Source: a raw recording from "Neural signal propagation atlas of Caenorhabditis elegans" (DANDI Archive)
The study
The authors activate single head neurons one at a time with a cell-sized two-photon spot, usually about every 30 s, while imaging calcium across the head, to measure how activity passes between neurons and compare this with the anatomical wiring.

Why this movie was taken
It is one excerpt of many similar recordings, not chosen for what it shows. The animal is an immobilized, awake young adult, wild-type background (AML462), with nuclear GCaMP6s (brighter = more calcium) and the light-activated actuator GUR-3/PRDX-2 throughout its neurons. Left: fluorescence; small spots are neuronal nuclei, much larger blobs probably not neurons. Right: change relative to the first 7 s, orange up, blue down, saturating at ±66%, each frame averaged with the one before. The laser is aimed at RMDL at 7.3–7.8 s and RMDVL at 38.1–38.6 s; a ring marks the aim from 3 s before each pulse, red during it. Each frame is a maximum projection of about 25 planes, 2 volumes/s, 0–58.49 s, so depth is lost. Motion and bleaching are uncorrected: movement gives paired orange and blue edges, and a flash only during a pulse can be laser artefact. Scale not recorded; the view may be rotated or mirrored.

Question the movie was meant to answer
Does calcium change in the targeted neuron or in other neurons after each pulse, and if so where, when and in which direction?

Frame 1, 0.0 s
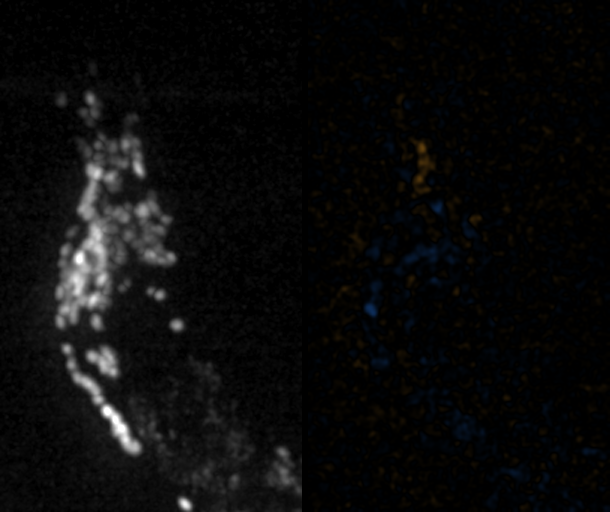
This is the brain of an awake, immobilized *C. elegans*. Sparse nuclei near the nose lead back into the crowded ganglia around the nerve ring, where most head neurons connect. The single-file chain trailing behind them is probably the retrovesicular ganglion and anterior ventral cord, which would put ventral on that side. The faint, diffuse patches further back are probably gut autofluorescence.

Each neuron carries GCaMP6s in its nucleus, which follows the cell's calcium with some lag and smoothing. Resting brightness also depends on expression, so a bright nucleus is not necessarily an active one. Light acting on GUR-3/PRDX-2 should depolarize the targeted cell. The targets, RMDL and RMDVL, are cholinergic head motor neurons that, from other work, drive head-bending muscle, contact other RMDs and SMDs, and can hold bistable membrane potentials. A pulse could therefore spread, switch a state or fade locally.

No pulse has been given, so current differences reflect spontaneous activity, noise or slight movement. An anterior group sits modestly above its own 7 s average, while a mid-ganglion band and one nucleus at the back of the ventral-side cluster sit below theirs. The network is thus not silent, and any evoked response must stand out from this drifting baseline.

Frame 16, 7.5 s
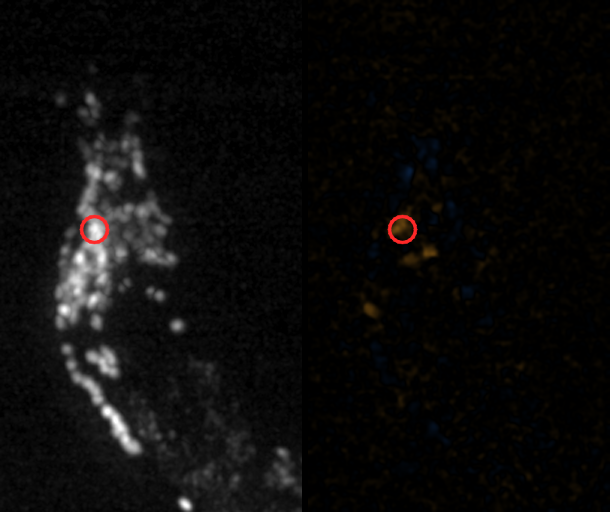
RMDL is now taking its first pulse, and its nucleus brightens inside the ring after sitting near baseline while the laser was only aimed. If this is calcium, light has probably produced hydrogen peroxide that PRDX-2 relays to GUR-3, depolarizing the cell and letting calcium in. A rise seen only during illumination could equally be laser light, and nuclear GCaMP6s lags the cytoplasm, so the test is whether RMDL stays bright once the pulse ends.

The other active nuclei do not owe their activity to this pulse. A pair just behind RMDL was already elevated at 6.0 s, and the nucleus at the back of the ventral-side cluster, low at the start, was up by 5.0 s, back near baseline at 6.0 s and is up again now. The anterior group has meanwhile slipped slightly below its average. These swings are probably spontaneous activity, partly mixed with small movements, so no spread from RMDL can be claimed yet.

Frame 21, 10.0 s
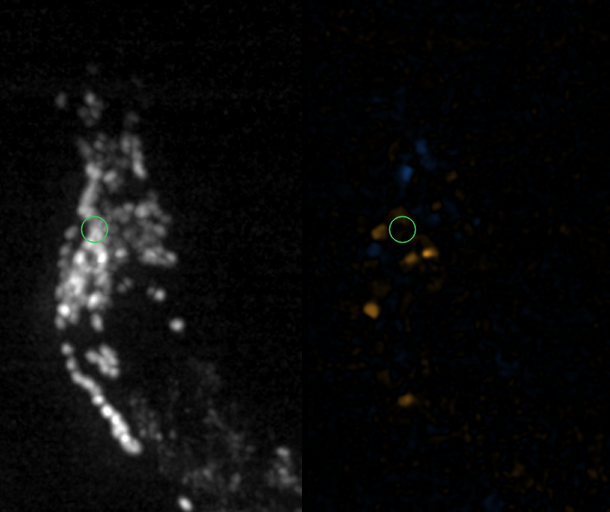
RMDL shows no calcium rise in the first seconds after its pulse. Its nucleus brightens by about 70% in the single volume at 7.5 s and is back at baseline in the next; what lingers at 8.0 s is only the two-volume average. Nuclear GCaMP6s normally decays more slowly than that, so most of the flash was probably laser light. This does not yet rule out direct excitation, because in other recordings from this study some targeted neurons show the same brief flash and start a slow rise only about 1–4 s later.

Other neurons do gain calcium. The nucleus at the back of the ventral-side cluster dips at 8.0 s, then climbs and holds, and one of the pair behind RMDL strengthens, but both were rising before the pulse. Two later risers are better candidates for spread: a nucleus in the presumed retrovesicular ganglion or cord, up from about 8.5 s, and one just ventral of RMDL, up from about 9 s.

Two neurons lose calcium. A separate nucleus behind that ventral riser drops by about a quarter between 7.5 and 9 s and stays down, and an anterior nucleus begins to fall as the pulse arrives, reaching about 40% below baseline by 10 s. Evoked inhibition or loss of tonic drive could do this, but one pulse cannot separate either from coincidence.

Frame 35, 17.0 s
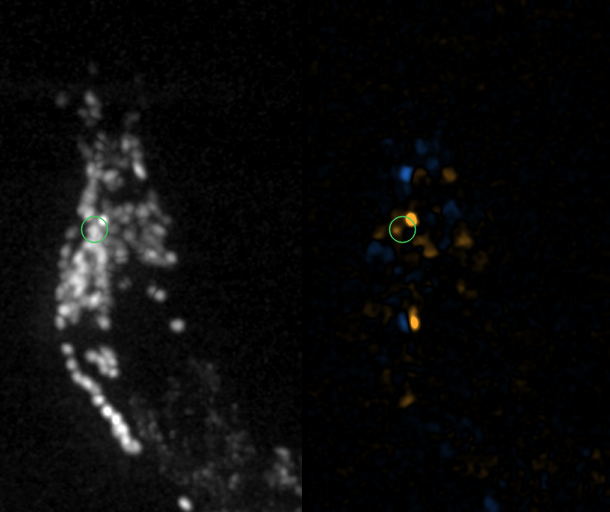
A neuron bordering RMDL now undergoes the clearest calcium rise so far. Its nucleus, at the edge of the aim ring, starts to brighten at about 11.5–12 s, some 4 s after the pulse, then climbs smoothly to roughly three times its resting brightness by 16.0 s. The ramp, without a matching dark edge, argues for sustained calcium entry rather than movement or laser light. Targeted neurons in other recordings from this study can start this late, so slow direct photoactivation of a cell near the spot is possible, as are delayed synaptic or peptide signalling and a spontaneous state change. A second, separate nucleus inside the ring begins to rise at about 14 s and is up by half at 16.0 s; it may be RMDL itself.

The two earlier candidates for spread did build: the neuron just ventral of RMDL and the cord-region nucleus both reached about 50% above baseline by 14–15 s, and both are falling back by 17.0 s. A dorsal-side mid-ganglion neuron starts to rise at about 14.5 s. Anteriorly, one nucleus has fallen to about half its starting level while another climbs slowly.

At 17.0 s a posterior ganglion nucleus jumps sideways for one volume, giving paired bright and dark edges, so the simultaneous dimming of the ventral-side nucleus may be displacement rather than falling calcium.

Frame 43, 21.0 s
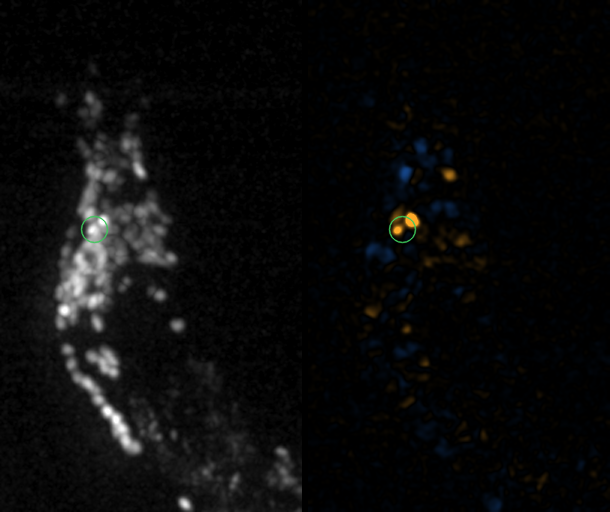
A second nucleus at the aim point is now gaining calcium strongly, while its neighbour at the ring's edge holds its high plateau. The nucleus inside the ring climbs from about 50% to 100% above baseline between 17.0 and 21.0 s, with a brief dip at 19.5 s, and a dark gap separates it from the neighbour. It may be RMDL itself, although another cell at a different depth could project there. Its rise began some 6–7 s after the pulse, later than the 1–4 s seen for responding targets in other recordings from this study, so slow direct photoactivation is unproven but not excluded. Recurrent excitation, electrical coupling or spontaneous activity could also recruit such a pair.

They are not alone: a dorsal-side mid-ganglion neuron holds about 50% above baseline, and one anterior nucleus stays raised while another stays low. Several neurons in different places therefore changed state within about 10 s of the pulse.

The posterior nucleus jumps sideways again for a single volume at 20.0 s and is back at once, as in a brief twitch. The ventral-side nucleus is bright again at 18.5 and 21.0 s, supporting displacement as the cause of its dimming. The cord-region candidate has faded after its transient.

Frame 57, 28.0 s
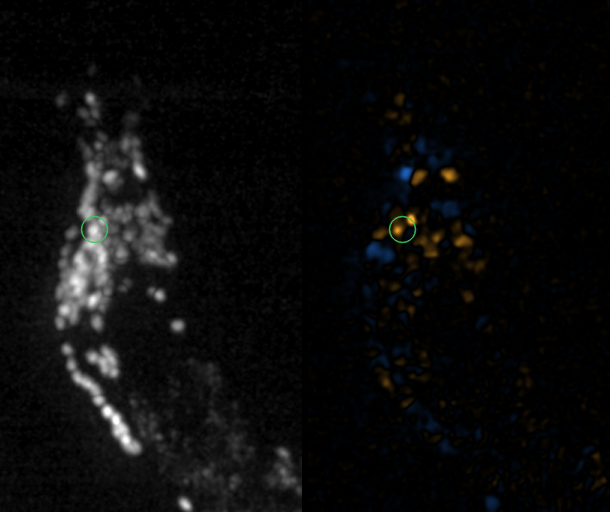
The two neurons at the aim point begin to lose calcium, so the edge cell's plateau was a transient lasting many seconds rather than a permanent switch. The edge cell holds until about 24.5 s, then falls to roughly half its peak rise by 28.0 s, while the possible RMDL slips only from about 100% to 80% above baseline. Their downturn from a similar moment fits common input or coupling, but the unequal rates suggest each cell clears calcium or loses excitation on its own schedule. Bleaching does not explain it, because the average brightness of the head is unchanged and other neurons are still gaining.

The raised anterior nucleus climbs from about 50% to 80–90% above baseline by 24–25 s and holds there, while its low counterpart stays down. The dorsal-side mid-ganglion neuron also keeps rising and peaks near 27 s at about 85% above baseline. The fading is therefore local to the aim point.

A nucleus beside the low anterior cell looks brighter at 22.0 and 28.0 s, but this flickers from volume to volume and is probably displacement. The posterior nucleus jumps sideways for one volume at 22.0 s, and fine edges multiply at 28.0 s, which may exaggerate the final drop.

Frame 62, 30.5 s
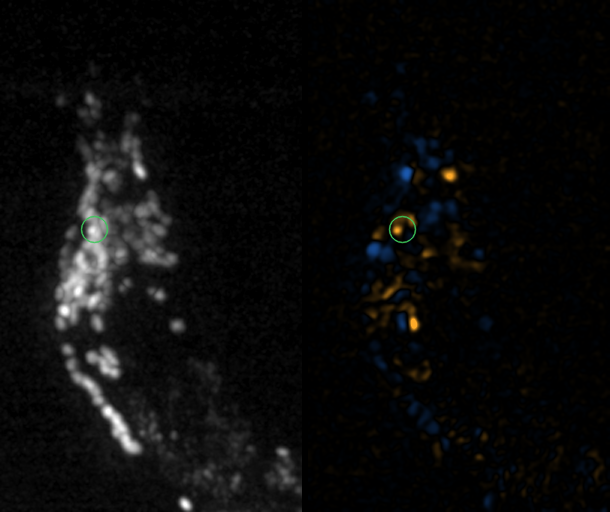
The paired transient is now separating: the neuron at the ring's edge keeps losing calcium, while the possible RMDL inside the ring holds. The edge cell is still distinct at 29.5 s but is only a faint remnant by 30.5 s, whereas its neighbour stays clearly raised throughout, at about 80% above baseline. Shared input may have helped recruit both, but each cell probably has its own excitability and calcium clearance, and RMDs can hold bistable potentials (PMC6602206). This matters for the coming RMDVL pulse, because the region will not start at rest.

The dorsal-side mid-ganglion neuron is also coming down, from its peak near 27 s to about 40% above baseline. The anterior pair keeps its opposite states. Of the two nuclei just behind the aim point, one is now about half its starting brightness and the other about a quarter down, each after a slow slide of many seconds, which favours falling calcium over a sudden displacement.

The rise beside the low anterior cell fades by 29.0 s, supporting displacement there. The posterior nucleus jumps sideways again at 30.0 s among streaks in the ganglion, another brief movement.

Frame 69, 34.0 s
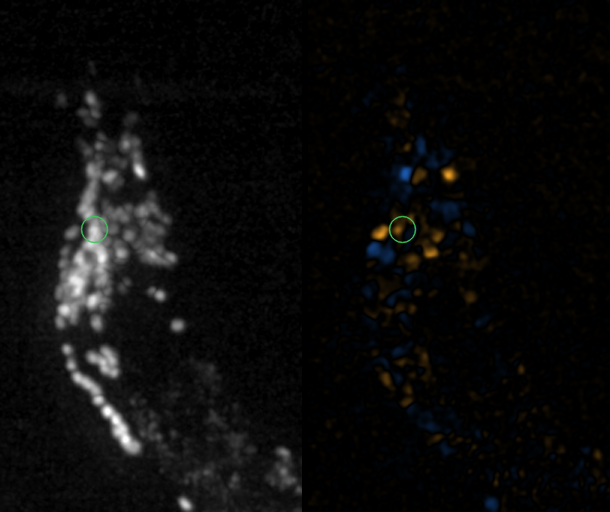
The possible RMDL is now slowly giving up its calcium plateau, several seconds after its partner at the ring's edge. It slips from about 80% above baseline at 30.5 s to roughly 50–60% by 33–34 s, while the edge cell remains a faint remnant. This supports separate calcium clearance or excitability in each cell. The dip at 34.0 s is a single volume amid new fine edges across the head, so that last step is probably exaggerated by movement.

Meanwhile, a neuron just ventral of the aim point gains calcium for the second time. It is the cell that rose between about 9 and 16 s and then fell back; it starts again at about 28.5 s, is stronger by 33.0–33.5 s and is clearest at 34.0 s. A repeat this long after the pulse, without a new one, suggests ongoing network activity and weakens the case that its first rise was evoked. The mid-ganglion nuclei that brighten at 34.0 s, and the ventral-side nucleus that dims then, could simply have shifted.

The two low nuclei behind the aim point and the opposed anterior pair persist, suggesting long-lasting activity states. RMDVL has not yet been stimulated, so these changes belong to its baseline.

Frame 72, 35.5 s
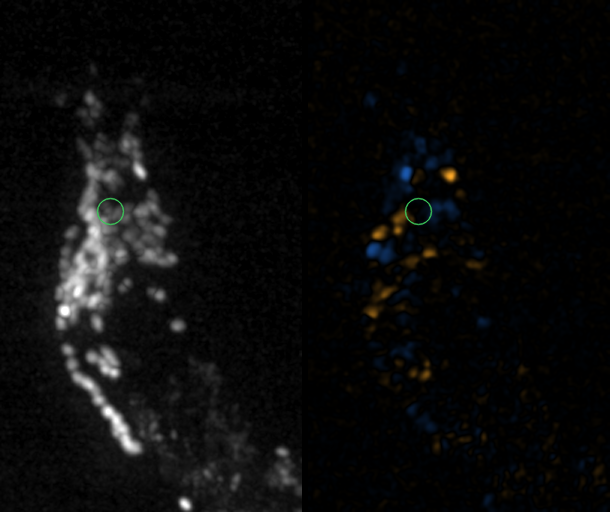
RMDVL, the next target, is sitting close to its resting calcium level in a region where other neurons are still active. Once the aim moves to it at 35.5 s, the nucleus there is dim and near baseline, so a rise after the pulse should be readable. Its surroundings complicate that: raised nuclei border it on the ventral side and lowered ones on the opposite side, so slight movement could bring either into its position.

The possible RMDL rebounds from its dip at 34.0 s but only to about 50–65% above baseline, so that dip was partly movement laid over a real, slow decline. The neuron just ventral of it has now overtaken it and holds its gain, which favours sustained calcium entry over displacement. The dorsal-side mid-ganglion neuron has almost returned to baseline.

The mid-ganglion rises mostly fade and the ventral-side nucleus brightens again within about a second, consistent with tissue settling back. The opposed anterior pair and the low nuclei behind RMDL remain unchanged.

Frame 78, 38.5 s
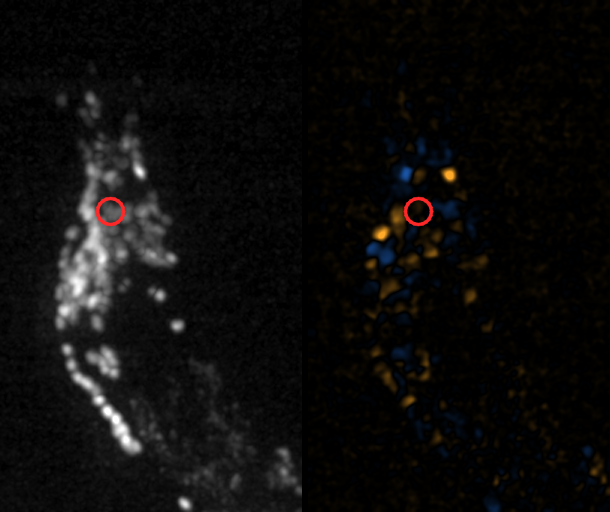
RMDVL is now taking its pulse, but its calcium has barely changed. Its nucleus stays near baseline while the laser is only aimed, and at 38.5 s shows just a trace of brightening. A faint lift also appears across tissue-free background at that moment, so stray laser light could explain the trace. Photoactivation may still be starting: GUR-3/PRDX-2 signalling takes time, nuclear GCaMP6s lags the cytoplasm, and averaging with the pre-pulse volume dilutes any early rise. The next several seconds are the real test.

The possible RMDL keeps losing calcium and is now only about 30% above baseline. The strongly raised nucleus nearby is the neuron just ventral of it, which holds its second rise and looks strongest at 38.5 s. This neuron, the cell bordering RMDVL and the raised anterior nucleus all weaken around 37.5 s and then recover. This shared flicker suggests slight movement or a brightness change more than synaptic drive, so I would not call it spread. The ventral-side nucleus dims again amid scattered ganglion edges, probably through displacement. The opposed anterior pair and the low nuclei behind RMDL persist.

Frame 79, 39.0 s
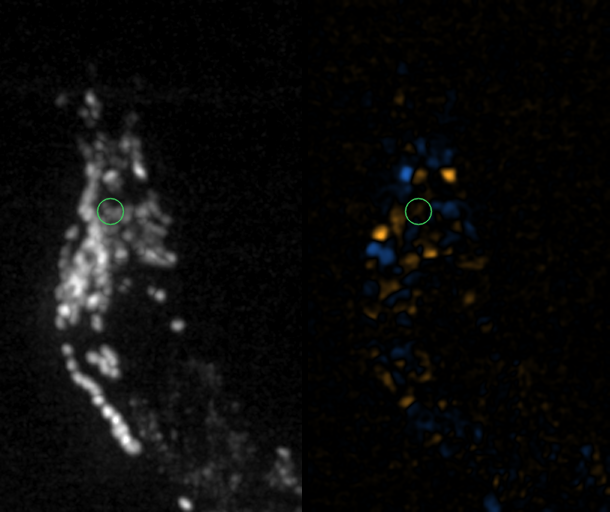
RMDVL has just come out of its pulse without a clear calcium response. The trace inside the ring at 38.5 s is still there at 39.0 s, perhaps slightly broader, but it is no larger than the flicker nearby, and the two-volume averaging still includes the pulse. The faint lift across the background has eased, so stray light may have contributed to the earlier trace. Half a second is early for nuclear GCaMP6s, so a slow rise driven by GUR-3/PRDX-2 could still follow, as could none if the light missed the cell or excited it too weakly.

No other neuron shows a new calcium change that would suggest fast spread. The neuron ventral of the possible RMDL stays strongly raised, the two nuclei behind it stay low, and the opposed anterior pair is unchanged, so their existing activity states persist through the pulse. The possible RMDL itself continues its slow fade. Small shape changes among the weaker ganglion signals are more likely slight displacement than synaptic recruitment.

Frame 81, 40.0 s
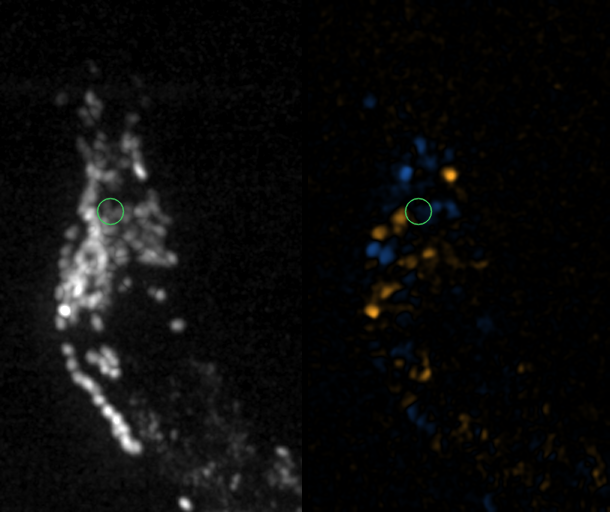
RMDVL is not building a calcium response in the second or so after its pulse. The trace inside the ring is gone by 39.5 s and slightly below baseline at 40.0 s, so it was probably stray light or flicker. Either the light excited the cell too weakly, or any depolarization has not yet raised nuclear calcium enough to see; a slower rise is still possible.

The nucleus at the back of the ventral-side cluster does brighten stepwise, strongest at 40.0 s. It also dipped and then climbed after the first pulse, so a link to stimulation is tempting. However, it swings without pulses too, often opposite to the neuron ventral of the possible RMDL, so a slight depth shift is the likelier explanation. A neuron bordering RMDVL, on the side toward the possible RMDL, looks brighter and more compact at 40.0 s, but RMDVL's simultaneous dimming could reflect a small shift. Two anterior nuclei also fade then, which again suggests movement.

The ventral neuron weakens slightly but stays raised, its low neighbours persist, and the possible RMDL is fading toward baseline.

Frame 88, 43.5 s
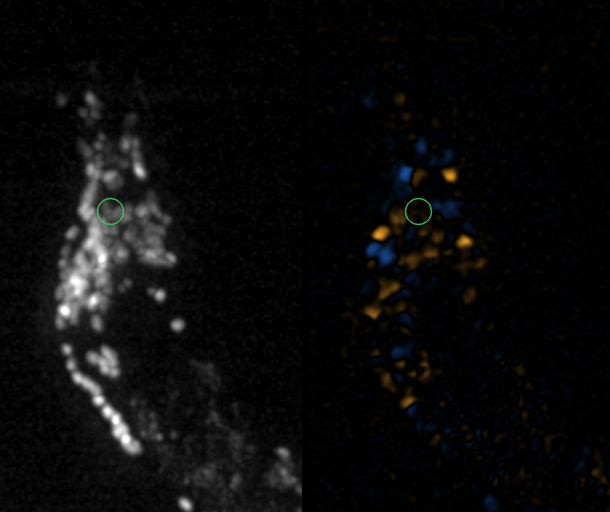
RMDVL still shows no clear calcium response about 5 s after its pulse. Its position stays near or slightly below baseline until a trace appears at 43.5 s, no larger than earlier flicker. The pulse may have depolarized it too weakly to raise nuclear calcium visibly, although the nucleus inside RMDL's ring needed 6–7 s to start rising, so a slow response is not yet excluded.

The dorsal-side mid-ganglion neuron behind RMDVL does gain calcium. It begins to rise at about 40.0–41 s, some 1.5–2.5 s after the pulse, is distinct by 42.0 s and has doubled its brightness by 43.0–43.5 s. The timing makes it a candidate for spread or off-target excitation. However, it also rose without this pulse, from about 14.5 s to a peak near 27 s and back to baseline by 37 s, so recurring spontaneous activity could explain it equally well.

The nucleus at the back of the ventral-side cluster weakens, recovers at 42.0 s and falls again, so its 40.0 s peak was not a lasting response. The neuron bordering RMDVL also wavers and weakens. The neuron ventral of the possible RMDL stays raised, its two neighbours stay low and the opposed anterior pair persists, while the possible RMDL is now only slightly above baseline.

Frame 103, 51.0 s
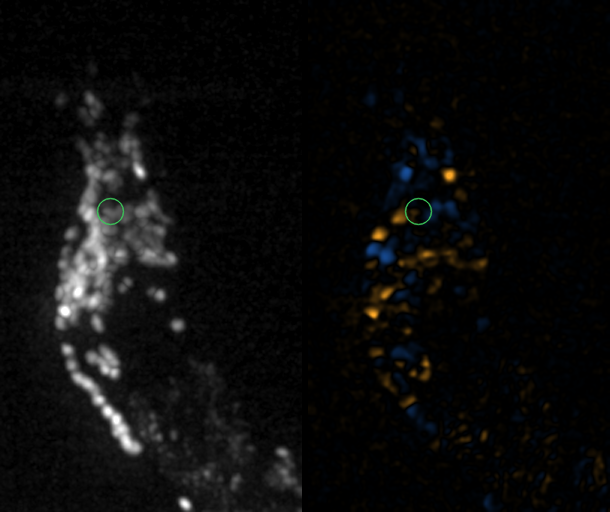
The dorsal-side neuron behind RMDVL completes its second calcium transient. Its nucleus peaks at about 44–45 s, more than double its resting brightness, then weakens from about 46–47 s and is nearly back to baseline by 51.0 s. This smooth decline, unlike the surrounding flicker, suggests that excitation ended and calcium was cleared. Whether RMDVL's pulse triggered it remains open, since the neuron had a similar transient before.

A nucleus inside RMDVL's ring now starts a slow rise. Its level is flat until about 45.5–46.5 s, 7–8 s after the pulse, then climbs to an average of about 30% above baseline by 50–51 s. It looks intermittent because many nuclei flicker together: RMDVL's position dims at 45.0 and 51.0 s just as the ventral-side nucleus brightens, as in a small shift in depth. That flicker sits on top of a rising level rather than explaining it. The delay resembles that of the nucleus inside RMDL's ring, so a slow direct response is possible, but a single trial cannot exclude spontaneous activity.

The posterior nucleus jumps sideways for one volume at 45.5 s. The neuron ventral of the possible RMDL stays raised, its low neighbours and the opposed anterior pair keep their states, and the possible RMDL itself has returned to baseline.

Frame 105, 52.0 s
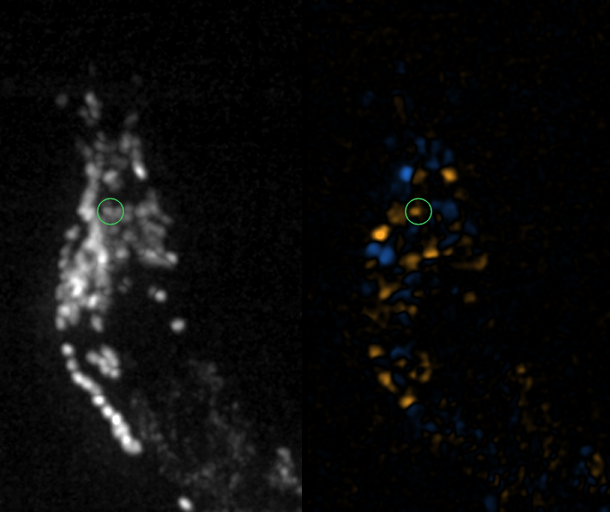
A small depth shift brings RMDVL's slow rise back into view. The signal inside the ring strengthens over 51.0–52.0 s in step with the nucleus beside the low anterior cell, while the ventral-side nucleus loses its brightness, the reverse of the change seen at 51.0 s. Isolated nuclei in the posterior ganglion also change within the same second, so this fast change affects much of the head and is not new synaptic drive. Sideways drift of the head is tiny, so each nucleus is probably being sampled at a slightly different depth, through slight body movement or the scan itself. Even between these swings, though, RMDVL's position remains above its resting level, which favours a real calcium rise underneath, now more than 13 s after the pulse.

The neuron ventral of the possible RMDL remains strongly raised through this shift, with its two low neighbours and the opposed anterior pair also unchanged. Their stability supports real, lasting differences in calcium. The ventral neuron was already active before RMDVL was stimulated, so it is not a response to that pulse.

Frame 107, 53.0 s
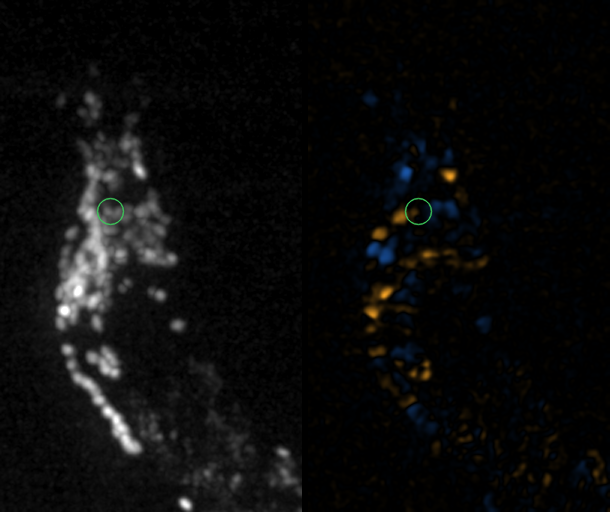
The head tissue swings back to the position it held at 51.0 s, so most of the changes in this second are not new neural activity. RMDVL's position loses most of its brightening by 53.0 s, as does the nucleus beside the low anterior cell, while the ventral-side nucleus becomes bright again from 52.5 s. Of the isolated posterior nuclei, one loses its rise and another drops below baseline. This is the third opposed switch in about two seconds, which fits small shifts in depth. RMDVL's level averaged over these swings is still raised, so the dimming does not show that its late rise has ended.

The neuron ventral of the possible RMDL stays raised but is weaker at 53.0 s, so it too is affected by these shifts; it dipped and recovered in the same way around 37.5 s. The neuron bordering RMDVL looks more compact and brighter, probably also through displacement, since it tends to move opposite to RMDVL's position. The two low neighbours and the opposed anterior pair keep their states.

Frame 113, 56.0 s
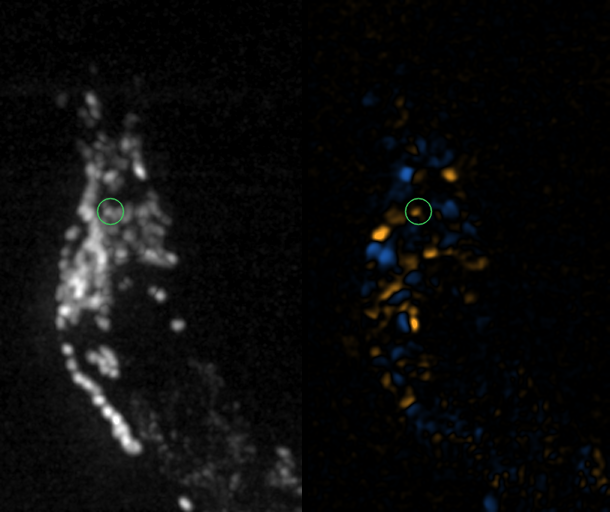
The neuron ventral of the possible RMDL is holding its calcium plateau: it is clearly raised again at 54.0–54.5 s, dips at 55.0 s and is strong at 56.0 s. Intrinsic bistability or continuing input could sustain such a state, but its start well before RMDVL's pulse rules that pulse out as the trigger.

RMDVL's position brightens and dims on the same schedule. Isolated posterior nuclei shift with it, and the ventral-side nucleus is weakest at 54.0 and 56.0 s, when RMDVL's position is brightest. The head is therefore still shifting slightly in depth. Beneath this flicker, RMDVL's position averages about 40% above its resting level and does not fall back to it, so its late, modest rise persists nearly 18 s after the pulse. The posterior nucleus jumps sideways again at 56.0 s.

The low neighbours of the ventral neuron and the opposed anterior pair keep their states throughout, so their lasting calcium differences outlive these shifts.

